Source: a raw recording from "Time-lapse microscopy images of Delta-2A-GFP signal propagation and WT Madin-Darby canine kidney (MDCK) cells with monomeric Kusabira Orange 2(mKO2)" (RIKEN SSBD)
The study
The authors engineered cultured cells with a synthetic cell-to-cell positive feedback loop. By design, Delta on one cell activates Notch on a touching cell, which then expresses Delta together with GFP (Delta-2A-GFP). The Notch response was amplified with a transcriptional cascade and Lunatic fringe.

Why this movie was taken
It is one of three recordings: circuit cells with Trigger cells, a control with labelled wild-type cells, and this one, with the cells aligned in a row by a method not recorded. Cells are MDCK (dog kidney epithelial). Green is GFP, reporting Delta expression from the circuit; magenta marks Trigger cells (inferred to be mKO2), which are inferred to present Delta constantly. Channel identities are inferred. There is no transmitted light, so non-fluorescent cells are invisible. The view is three adjoining tiles with seams at one and two thirds of the width. There are 95 frames, 15 min apart (0 to 23.5 h), at 1.28 µm per pixel, as listed by the archive; time since plating and any stimulus time are unknown. Background was subtracted in each frame, which removes field-wide changes; the brightest cells are saturated and fine green speckle is noise.

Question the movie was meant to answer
In cells aligned in a row with Trigger cells, does the GFP signal change over time, and if so where and when relative to the Trigger cells?

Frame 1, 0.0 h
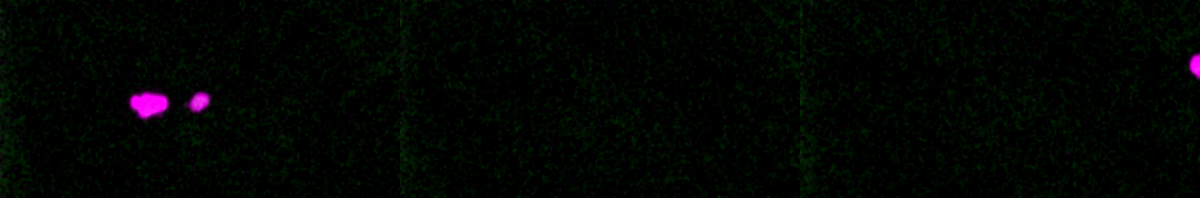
The system is a row of MDCK epithelial cells carrying an engineered relay. When Delta on one cell engages Notch on a touching neighbour, Notch is cleaved and its intracellular domain enters the nucleus. There, by design, it drives a transcriptional cascade that makes Delta and GFP from one transcript. Lunatic fringe, a glycosyltransferase, sensitises Notch to Delta. Each activated cell should therefore become a Delta sender, and because the ligand is membrane-bound, activation can pass only through contact. Trigger cells, inferred to present Delta constantly, provide the start. Aligning the cells should restrict contacts mostly to neighbours along the row, so the movie asks whether activation travels along it, and how far.

At present the relay looks off. The Trigger marker shows a compact clump, probably two or more cells, a single cell a short gap away, and another at the far end of the row, while no responder between or beside them has GFP above the noise. The single Trigger cell's slightly paler tint is weak GFP-channel signal; bleed-through is unlikely, because the clump carries more marker yet shows almost none. It could be autofluorescence or an overlying cell. Circuit cells presumably fill the dark stretch, but without GFP they are invisible, so their number and continuity are unknown. Notch signalling may already have begun, since transcription, translation and GFP maturation delay the reporter by hours.

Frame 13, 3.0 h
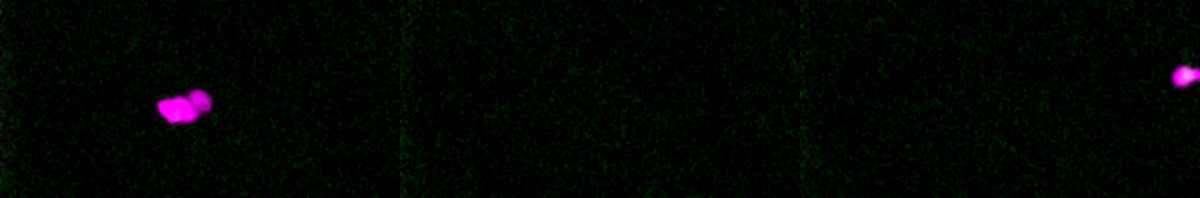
The relay remains silent around the joining Trigger cells: no responder beside or between them has GFP above the noise after three hours of recording. Any circuit cell touching a Trigger may still be in the hidden steps of Notch cleavage, cascade build-up and GFP maturation, or may not yet have received enough Delta.

The Trigger cells, meanwhile, are motile. The clump changes outline and moves along the row toward the single Trigger cell, which reshapes but largely holds its place; the last of the gap closes between 2.5 and 3.0 h, when the two abut or overlap. They probably crawled together and may be forming cadherin junctions, as MDCK cells do on meeting. Such movement changes which circuit cells can receive Delta. The single cell's paler tint has faded, arguging against rising GFP there.

The far Trigger cell has moved further into view, and GFP-channel signal overlaps it: weakly at 1.0 to 1.8 h, then strongly from 2.8 h. The clump carries a similarly bright marker without this signal, so simple bleed-through is unlikely. An early GFP-positive responder lying over the Trigger would fit, but autofluorescence of a rounded cell is possible, so activation is not yet established.

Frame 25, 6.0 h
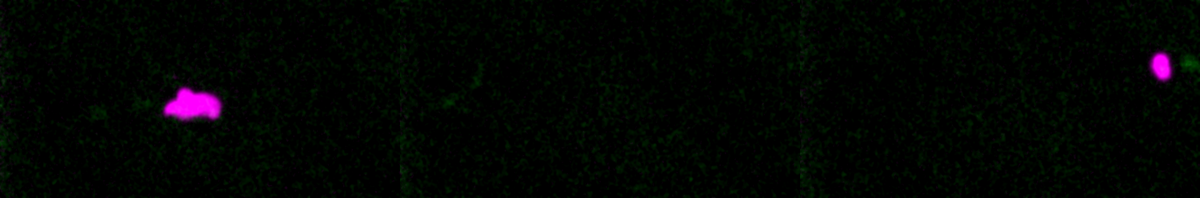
The relay is probably beginning to report at the far end of the row, where a responder next to the lone Trigger cell seems to be switching on Delta-GFP. GFP appears along that Trigger's edge from 5.2 h and just beyond it at 5.5 h, and remains as a dim patch on its outer side at 6.0 h. Contact-dependent Notch activation, followed by cascade build-up and GFP maturation, would explain both the location and the delay of hours. The signal that overlapped the Trigger itself stays strong to about 3.5 h and has faded by 4.5 h, so the Trigger was not accumulating GFP.

Fainter GFP-channel traces at 6.0 h behind the joined Trigger cells, and farther along the row beyond them, barely exceed noise. The distant traces touch no visible Trigger; if real, they could reflect leaky expression, an earlier contact or relay through dim cells, so spread is not yet shown.

The joined Trigger cells stay together and keep reshaping, consistent with adhesion, while the far one migrates inward from about 4.5 h.

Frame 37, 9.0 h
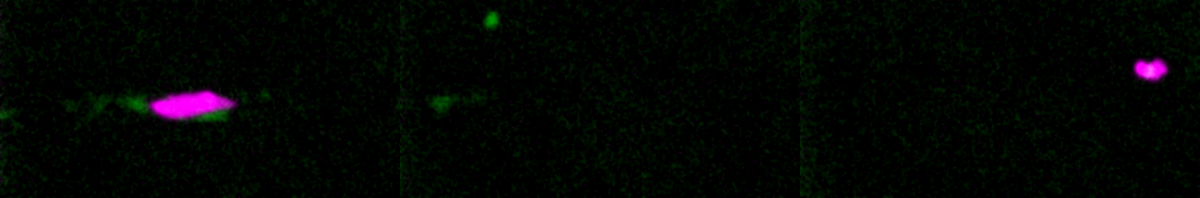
The relay is now reporting around the joined Trigger cells. Delta-GFP appears at their outer tip from about 7.0 h and strengthens, and from about 8.0 h it also lies along their flank, with dimmer patches farther out along the row. This pattern fits Notch activation in touching cells. The nearest outer patch is traceable by 6.5 h, as early as the tip signal, so it is not simply relayed from the tip; an earlier contact or leaky expression could explain it.

The distant trace noted at 6.0 h was real: it resolves into two GFP-positive cells. One stays in the row and brightens, and from about 8.5 h a dimmer neighbour appears beside it on the side toward the middle, where secondary activation or a dim migrant would fit. The other leaves the row and rounds up by 8.0 h, perhaps for division or while detaching, so some of its brightening may be GFP concentrated in a compact cell. No continuous GFP links this group to the Triggers.

The far Trigger parts from its GFP-positive neighbour, which leaves view by 8.0 h, and becomes lobed from 7.5 h, perhaps because it is two cells. A pale spot forms where the lobes meet; the marker is saturated there, so bleed-through from overlapping cells and a small GFP-positive body cannot be told apart.

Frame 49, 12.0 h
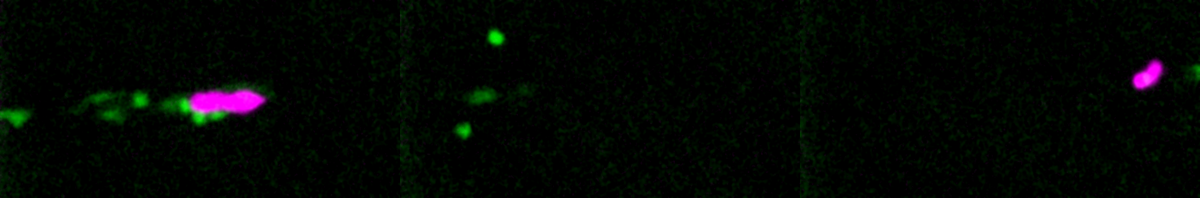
The relay is now on more strongly in cells touching the joined Triggers and in the row outward of them, where several separate Delta-GFP cells have brightened, as far as the edge of view. That is what sustained Notch input, or feedback from newly made Delta, would produce. Because these cells brighten together, with no clear stepwise front, relay remains unproven.

The activated cell on the Triggers' flank very probably divides: it rounds into one bright sphere at 10.2 h, which is replaced at 10.5 h by two similar round bodies. One stays against the Trigger and spreads by 11.5 h; the other strays, then regains contact by 12.0 h. Both carry GFP, so division also adds Delta senders. The cell at the Triggers' outer tip rounds up at 9.2 h, and two bodies lie there by 10.5 h, perhaps another division.

In the isolated group, the established in-row cell lies against its dimmer neighbour, then appears to leave the row and rounds by 11.5 h, while the neighbour stays and brightens. A still fainter patch shows ahead of it from about 11.8 h. The first off-row cell has stayed round for about four hours, too long for ordinary mitosis, so poor adhesion or detachment is likelier.

A GFP-positive cell reappears beyond the far Trigger, still separated by a dark gap, and the middle of the row remains silent.

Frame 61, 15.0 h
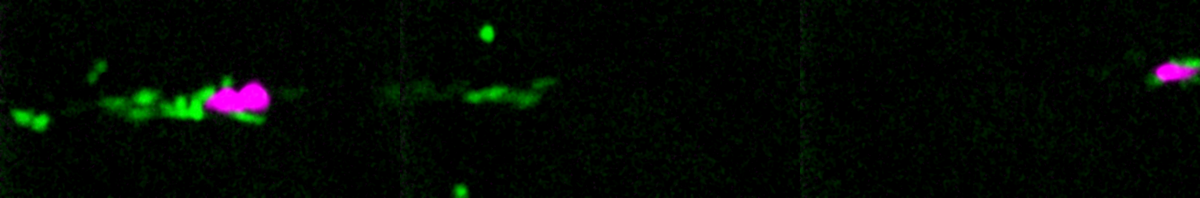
The isolated group grows by both division and new reporting. Its established in-row cell rounds into a sphere at 12.2 h and becomes two equal, touching bodies by 12.5 h, which then spread along the row: a clear division that doubles the Delta senders. Beside them, a barely detectable neighbour brightens progressively from about 12 h; at 14.0 h part of it rounds into a bright sphere that is two bodies by 14.2 h, probably a second division. Fainter patches emerge on the side toward the joined Triggers from 13.5 h. Delta passed from cell to cell would explain this gradual brightening next to senders, with no visible Trigger, though leaky expression or earlier Trigger contact could still contribute. The middle of the row remains silent.

Around the joined Triggers, GFP strengthens outward and along both flanks as the Triggers draw into a shorter clump. Responders move and change shape here, so part of the spread is rearrangement.

The far Trigger extends back toward GFP-positive cells and meets them at about 14.0 h; by 15.0 h they flank it. They had GFP before this contact, so the meeting is migration, not fresh activation.

Both off-row cells stay round, and one drifts farther away, as poorly attached cells would. Their persistent GFP may simply be stable protein.

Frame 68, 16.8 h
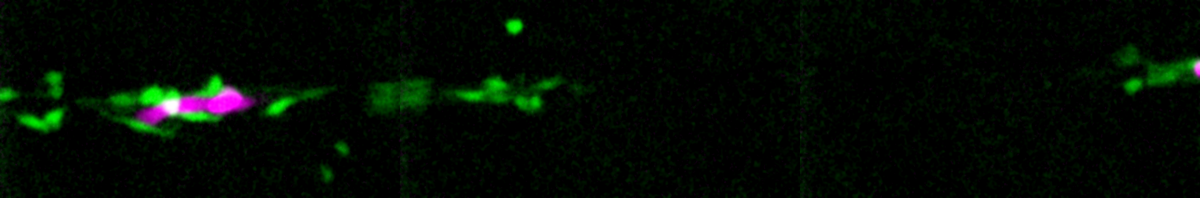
The relay now gives its clearest sign of spreading without a visible Trigger. Between the joined Triggers and the isolated group, faint traces become an evenly lit Delta-GFP patch that brightens about fourfold from 15.0 to 16.8 h without rounding. It probably represents flattened responders next to the group's established senders, which fits activation by their new Delta, though slow leaky expression remains possible. The patch straddles a tile seam where the tiles overlap, so it is recorded twice and is only about half as broad as it looks.

Division adds to the isolated group: a cell at its leading side rounds at 15.8 h and is two bodies by 16.2 h. The drifting off-row cell also divides, becoming two touching bodies at 15.5 h that part by 16.0 h. Each is dimmer and about half the mother's size, and their combined GFP is little changed, as expected of stable protein shared between daughters.

A GFP-positive cell slips from the Triggers' flank past their inner tip and elongates toward the patch, so migration also narrows the dark gap. The joined Triggers stretch outward among their responders; the strong overlap at 16.8 h is probably a responder lying across one, not a Trigger activating.

As the far Trigger leaves view, GFP-positive cells remain behind it, and fainter ones facing the silent middle brighten, suggesting continued activation.

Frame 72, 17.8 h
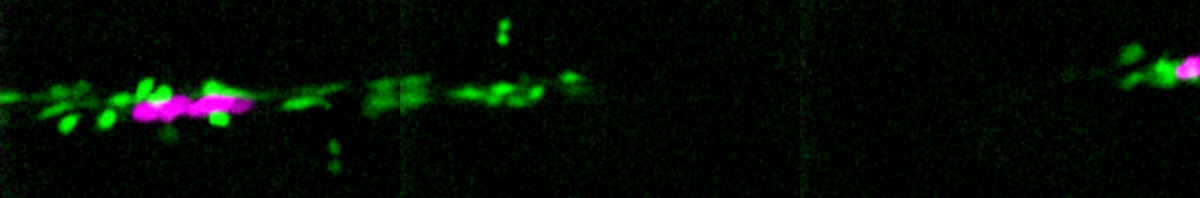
Cell division continues alongside the relay, so some of the new Delta-GFP bodies are daughters rather than freshly activated cells. The round off-row cell beside the isolated group splits into two smaller, similar bodies between 17.5 and 17.8 h, most likely by cytokinesis after hours of weak adhesion.

At the joined Triggers, an elongated flank responder disappears as a sphere appears at their outer end by 17.0 h, then becomes two-lobed. It is probably the same cell entering mitosis, but its daughters cannot be followed. The bright responder above the Triggers resolves into two bodies by 17.8 h, either dividing or separating. The strong overlap shrinks, supporting the overlying-responder reading.

The patch between the joined Triggers and the isolated group keeps brightening, and dim GFP at the isolated group's leading margin strengthens too, both next to established senders as relay would predict. A faint GFP-positive cell emerges beside the Triggers from 17.5 h, possibly newly activated. The far Trigger re-enters among its responders, while the middle stays silent.

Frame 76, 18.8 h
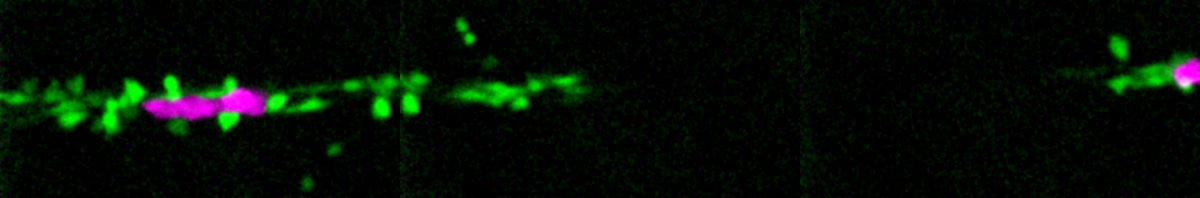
GFP-positive cells now link the joined Triggers almost continuously to the isolated group, but movement and shape change explain this better than fresh relay. A responder stretched along the Triggers' upper flank separates from the body behind it, slides past their inner tip and rounds up there by 18.5 h. Farther along, the tip of an elongated cell becomes a compact body, or a new cell emerges, bridging most of the remaining gap at 18.8 h.

The seam patch resolves into a bright sphere beneath dimmer cells by 18.2 h. The apparent second sphere is the same cell recorded twice where the tiles overlap: the two copies match in size and keep a constant spacing as they move. Rounding concentrates GFP, so the jump in brightness need not mean new synthesis. The sphere may be mitotic, but it is still single at 18.8 h.

The off-row daughters stay paired, while the dimmer pair on the other side drifts apart, suggesting weak adhesion. Dim GFP at the isolated group's leading margin has strengthened since 17.8 h, but the middle remains silent despite activated cells at both its borders.

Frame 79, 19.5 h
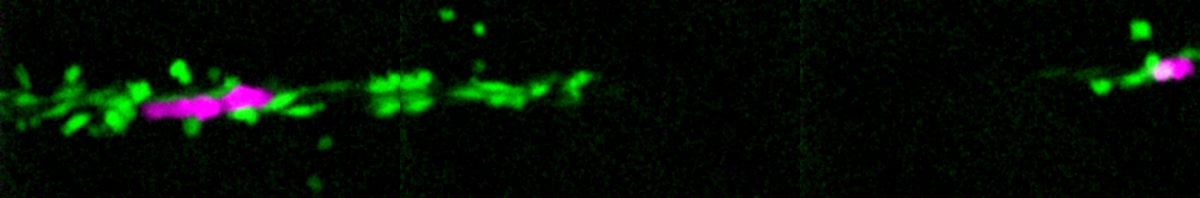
Migration, cell rounding and spreading dominate this interval, with little new territory activated. At the far end, the Trigger moves inward and resolves into two adjoining bodies, probably two cells. Only the inner body turns pale, so a Delta-GFP responder lying across it is likelier than uniform bleed-through. The elongated responder tip facing the middle becomes a compact bright body by 19.2 h, and another compact responder stands out against the Trigger by 19.5 h. Their brightening probably reflects GFP concentrated by rounding, perhaps before mitosis. The nearby off-row cell also rounds, but none visibly divides.

Above the joined Triggers, a responder detaches as a sphere by 19.2 h and becomes two-lobed and unequal by 19.5 h. At the tile seam, the bright sphere flattens into an elongated cell by 19.2 h without splitting, so its rounding was probably loosened adhesion rather than division. The link to the joined Triggers remains thin.

The off-row daughters now separate, so their pairing was temporary. A faint haze just ahead of the isolated group's leading cell begins to rise above the noise, but most of the middle stays silent.

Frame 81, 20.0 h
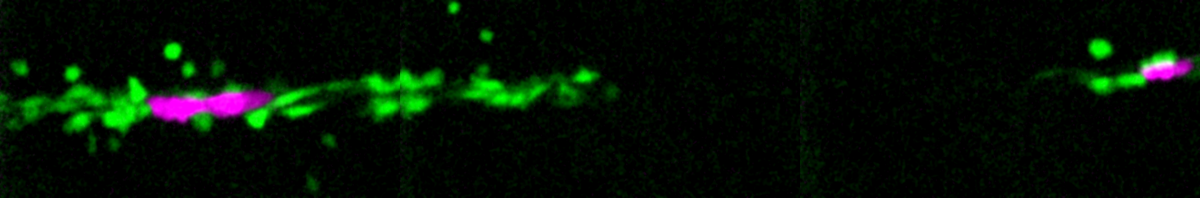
Contact-driven relay may be edging toward the silent middle: a faint GFP-positive body appears just ahead of the isolated group's leading cell, hinted at 19.8 h and clearer at 20.0 h. A hidden responder switched on by that sender's Delta would fit, but a dim cell moving out from the group is equally possible. The rest of the middle stays dark.

At the far end, the compact responder flattens along the Trigger's flank without dividing, probably enlarging their contact. The pale overlap shrinks to their shared border, supporting an overlying responder over Trigger activation. The rounded cell at the row's inner end also respreads, so its earlier brightening need not have meant mitosis.

At the joined Triggers, which shorten slightly, the two-lobed off-row responder separates into unequal bodies, favouring loosening of two attached cells over symmetric division. Two dim bodies appear on the opposite side at 19.8 h, either migrants or newly reporting cells. The strand toward the isolated group brightens, strengthening that link.

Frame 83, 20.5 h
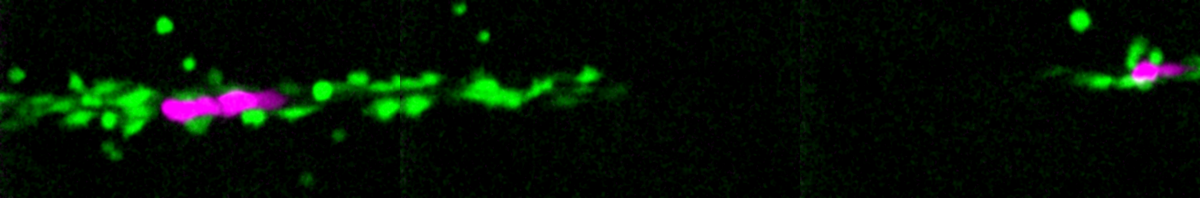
Contact remodelling outpaces new activation in this interval. At the far end, the Delta-GFP layer along the Trigger's flank resolves by 20.2 h into a small round body and a taller one that elongates away from the row. Their unequal shapes suggest two adjoining responders separating, though a division cannot be excluded. As the Trigger compacts and moves inward, its pale overlap disappears from that flank and reappears where it meets the row's inner responder. Overlap that follows contact so quickly again argues against activation of the Trigger. The nearby off-row cell stays round and drifts away, consistent with weak adhesion.

Beside the joined Triggers, the strand toward the isolated group thins as a bright sphere appears within it at 20.5 h. A stretched responder probably rounded up, either entering mitosis or losing grip, concentrating its GFP.

The faint body ahead of the isolated group persists and elongates, so it is a real cell, but its dimness and extension leave migration as likely as relay. The rest of the middle stays silent.

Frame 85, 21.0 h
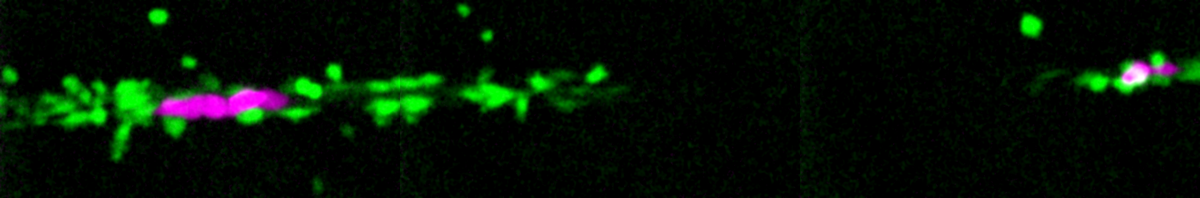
Division now adds a Delta-GFP cell near the joined Triggers' inner tip. The sphere in the strand becomes two equal, touching lobes within 15 minutes, and the pair stays together at 21.0 h. This favours mitosis over the lost grip considered at 20.5 h. The daughters probably inherited their GFP, so the extra sender need not mean fresh Notch activation.

At the far end, the tall responder folds back against the Trigger by 20.8 h, and the Trigger's inner body is strongly pale by 21.0 h. A change this fast again fits a responder lying over it. Nearby, a faint, thin cell stretches toward the middle without brightening, suggesting migration rather than relay.

Responders pack against the joined Triggers' outer end, while one elongates away from the row, reaching over the two dim off-row bodies there. A short process or cell also projects from the isolated group. The dim zone ahead of that group brightens and its edge creeps forward, which fits new activation beside established senders, although a thin migrating cell would look similar. The middle beyond it stays silent.

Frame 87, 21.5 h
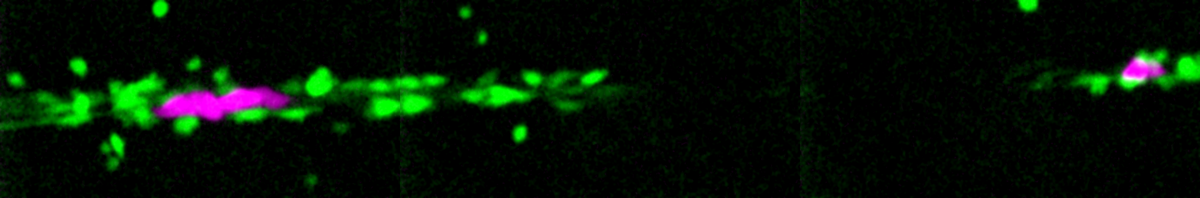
Cells leave the row while the relay's dim margin creeps forward. The responder that was elongating from the joined Triggers' outer end pulls free by 21.2 h, keeping a pointed tip, and by 21.5 h is a bright body beside two smaller, dimmer ones. A dim pair has lain off the row at this place since 19.8 h, so the responder has probably moved in among them; fragmentation or apoptosis need not be invoked. The projection from the isolated group thins and lengthens, then is replaced by a separate round body, so it was probably a departing cell. Out of contact, these cells can no longer pass Delta to the row, though their GFP persists.

Near the Triggers' inner tip, the two lobes and a neighbouring body pack into one bright mass by 21.5 h.

The far Trigger compacts, and its pale overlap retreats to its margins, again fitting overlying responders. A bright, compact responder appears on its outer side, by rounding or by entering view. Ahead of the isolated group, dim GFP extends slightly farther toward the middle, where a trace at the limit of detection may be appearing.

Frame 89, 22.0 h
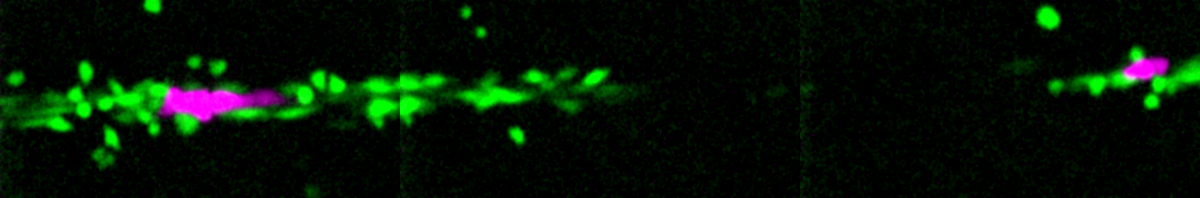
The middle of the row is starting to report. A very faint GFP-positive body becomes distinct there at 21.8 h and persists at 22.0 h, away from visible senders at either border. It could be weak Notch activation through dim intermediates, leaky expression or a migrant. It lies beside the tile seam, and the second trace across the seam is very probably the same cell, because the spacing matches that of cells recorded twice at the other seam. Ahead of the isolated group, the dim margin also keeps brightening.

Toward the far Trigger, a faint stretched cell becomes a compact, brighter body. The GFP total there hardly changes, so rounding has probably concentrated existing protein; a dim patch remains ahead of it. The Trigger's overlying responders retract further. A small round responder appears beneath it by 21.8 h, and the outer compact responder respreads without dividing.

The bright mass at the joined Triggers' inner tip separates into three bodies, as two daughters plus a neighbour would. At their outer end, packed responders break into many small, round bodies, through rounding, loosening or fragmentation. The Triggers' inner arm dims, probably as it thins.

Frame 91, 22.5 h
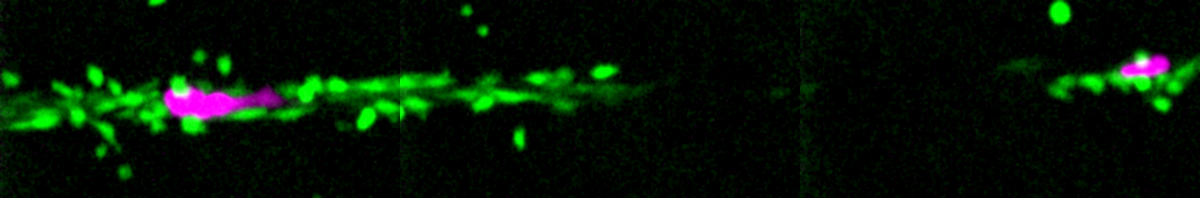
Respreading and cell rearrangement dominate, but dim cells facing the middle also gain GFP. Ahead of the isolated group, total GFP in the dim margin rises by over a third in 30 minutes as it lengthens. The faint cell ahead of the far group stretches and brightens, its total GFP also rising by more than half, which movement alone would not explain. Both lie near established senders, as relay predicts. The middle trace persists and strengthens slightly, so it is a real, weakly expressing cell.

At the joined Triggers' outer end, several compact responders flatten back into the row, favouring rounding over the fragmentation considered at 22.0 h. The bright departed cell elongates too, so it looks viable, while the two dim bodies beside it are uncovered again and drift apart. Responders round up or slide onto both Trigger groups, producing pale overlap within 30 minutes, too fast for Trigger activation.

Toward the middle, the far group's innermost responder respreads into a lobed, dimmer shape. Below the strand toward the isolated group, a bright responder separates from its neighbours and edges off the row.

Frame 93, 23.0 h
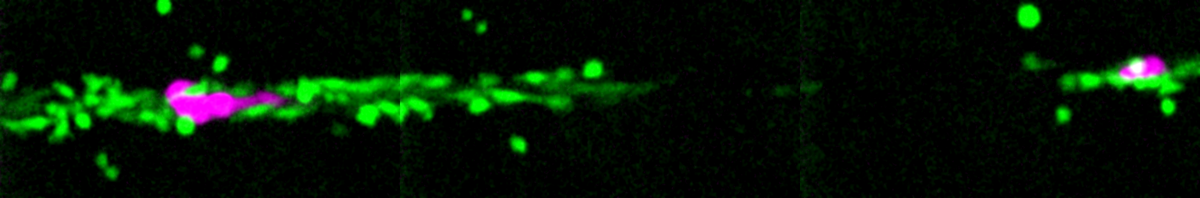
Responders leave the far group while dim GFP keeps building on both sides of the dark middle. At the far group, the lobed innermost responder resolves into two: its lower lobe rounds up by 22.8 h and leaves the row by 23.0 h, while the upper one stays attached. They were probably two adjoining cells or recent daughters, and the one that leaves can no longer pass Delta to the row. The faint cell ahead of them pulls in to a brighter, compact body with a short tail toward the group. Rounding concentrates its GFP, but its total also rises by about half, so it is probably still making protein.

The isolated group's dim leading margin brightens further and stretches toward the middle. A new front cell activated by its neighbours or a spreading, already active cell would both fit. The middle trace persists, and a smaller faint body beside it on the isolated group's side is now distinct, so two weak cells report there.

The elongated departed responder near the joined Triggers is no longer seen off the row at 23.0 h and has probably rejoined it. The two small off-row bodies come together again. The responder edging off below the strand rejoins its neighbours too, so its departure was not sustained.

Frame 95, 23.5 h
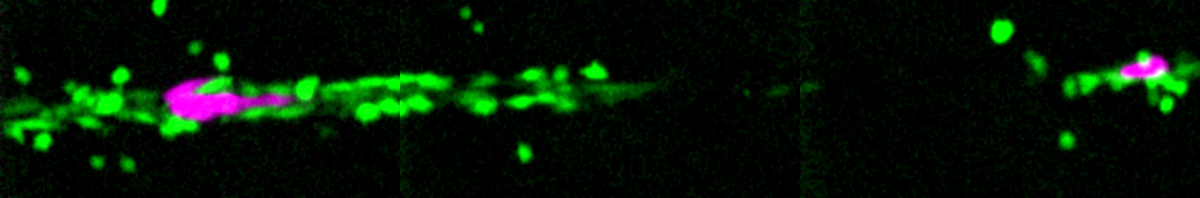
By the end of the recording, responders are still exchanging contacts and the relay has not visibly crossed the middle, although its dim margin is still moving in. The isolated group's leading GFP is brighter and reaches a little farther than at 23.0 h, having advanced about 170 µm since 12.5 h, roughly 15 µm per hour. In the middle, the weak trace and the small body beside it both persist and look brighter, so something there is slowly reporting; leaky expression and weak Notch input both fit.

The faint cell near the far group stretches into a thin shape reaching the bright off-row cell by 23.2 h, then shortens as that cell drifts away. So brief a contact need not transfer enough Delta, and any response would take hours to report.

The far Trigger's pale overlap clears within 15 minutes as a small responder appears at its edge, again fitting an overlying cell. At the joined Triggers, the round responder beneath flattens along their flank, while others round up at the row's outer margins. The two small off-row bodies separate again. Overall, GFP appeared hours after the start near Triggers and in the isolated group, then spread from both. Relay is plausible, but migration, division and leaky expression prevent proof.

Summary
In this circuit, Delta on one MDCK cell should activate Notch on a touching neighbour, which then makes Delta and GFP and can activate the next. Cascade build-up and GFP maturation delay the reporter by hours. No responder was visibly on at 0 h. The moving Trigger cells joined by 3 h. GFP-channel signal overlapped the far Trigger at about 3 h, and Delta-GFP appeared beside it from 5.2 h and around the joined Triggers from 7 h, strengthening by 12 h. A separate group with no visible Trigger emerged from traces seen at 6 h, gained a dim neighbour at about 8.5 h and others from 12 h, and was nearly linked to the joined Triggers by 18.8 h. Several of its cells divided, at 12.5, 14.2 and 16.2 h, so its growth is part division and part new reporting. Migration and rounding rearranged the activated cells, and some left the row. The group's dim margin crept about 170 µm toward the middle between 12.5 and 23.5 h, brightening as it went. Most of the middle stayed silent, apart from one or two weak cells that became distinct from about 21.8 h and slowly brightened.

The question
Yes, Delta-GFP changes over time. It rises beside Trigger cells and outward along the row, but also in an isolated group beyond them. The movie answers "where and when" partly. The frames at 0, 12 and 19.5 h show the rise from no visible responders to an almost continuous activated stretch; 21.5 and 23.5 h show its slow extension toward the middle. Relay is plausible because dim cells appear next to established senders and brighten gradually, gaining total GFP rather than only concentrating it. It is not proven: responders are invisible before activation, cells migrate and divide, and the isolated group may reflect leaky expression or earlier contact. The earliest outer patch appeared as soon as the signal touching the Triggers, which a simple stepwise front does not predict. Cells at the tile seams are recorded twice, so counts there are inflated. There is no Notch-blocked or Trigger-free comparison here.

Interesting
1. The isolated group switches on without a visible Trigger. Leaky Delta may start the feedback spontaneously, or an earlier contact may persist as memory. The observation is firm, the cause uncertain. Trigger-free rows, with and without a γ-secretase inhibitor, would test this.

2. Off-row cells stay GFP-positive for hours without visible contact, and two of them divide there. After one division, at 15.5 h, the daughters' combined GFP roughly matched the mother's, which favours stable protein over continuing synthesis. Unseen neighbours may still touch them. A destabilised reporter, with or without Notch inhibition after separation, would distinguish stable GFP from sustained Notch activity.

3. The middle remains mostly dark with senders at both borders, while the isolated group's dim margin advances at roughly 15 µm per hour. The margin could contain recently activated cells or thin migrants; the middle may lack cells, contacts or time. I am confident of the pattern, not the reason. A constitutive nuclear marker in responders would reveal gaps and separate migration from activation.

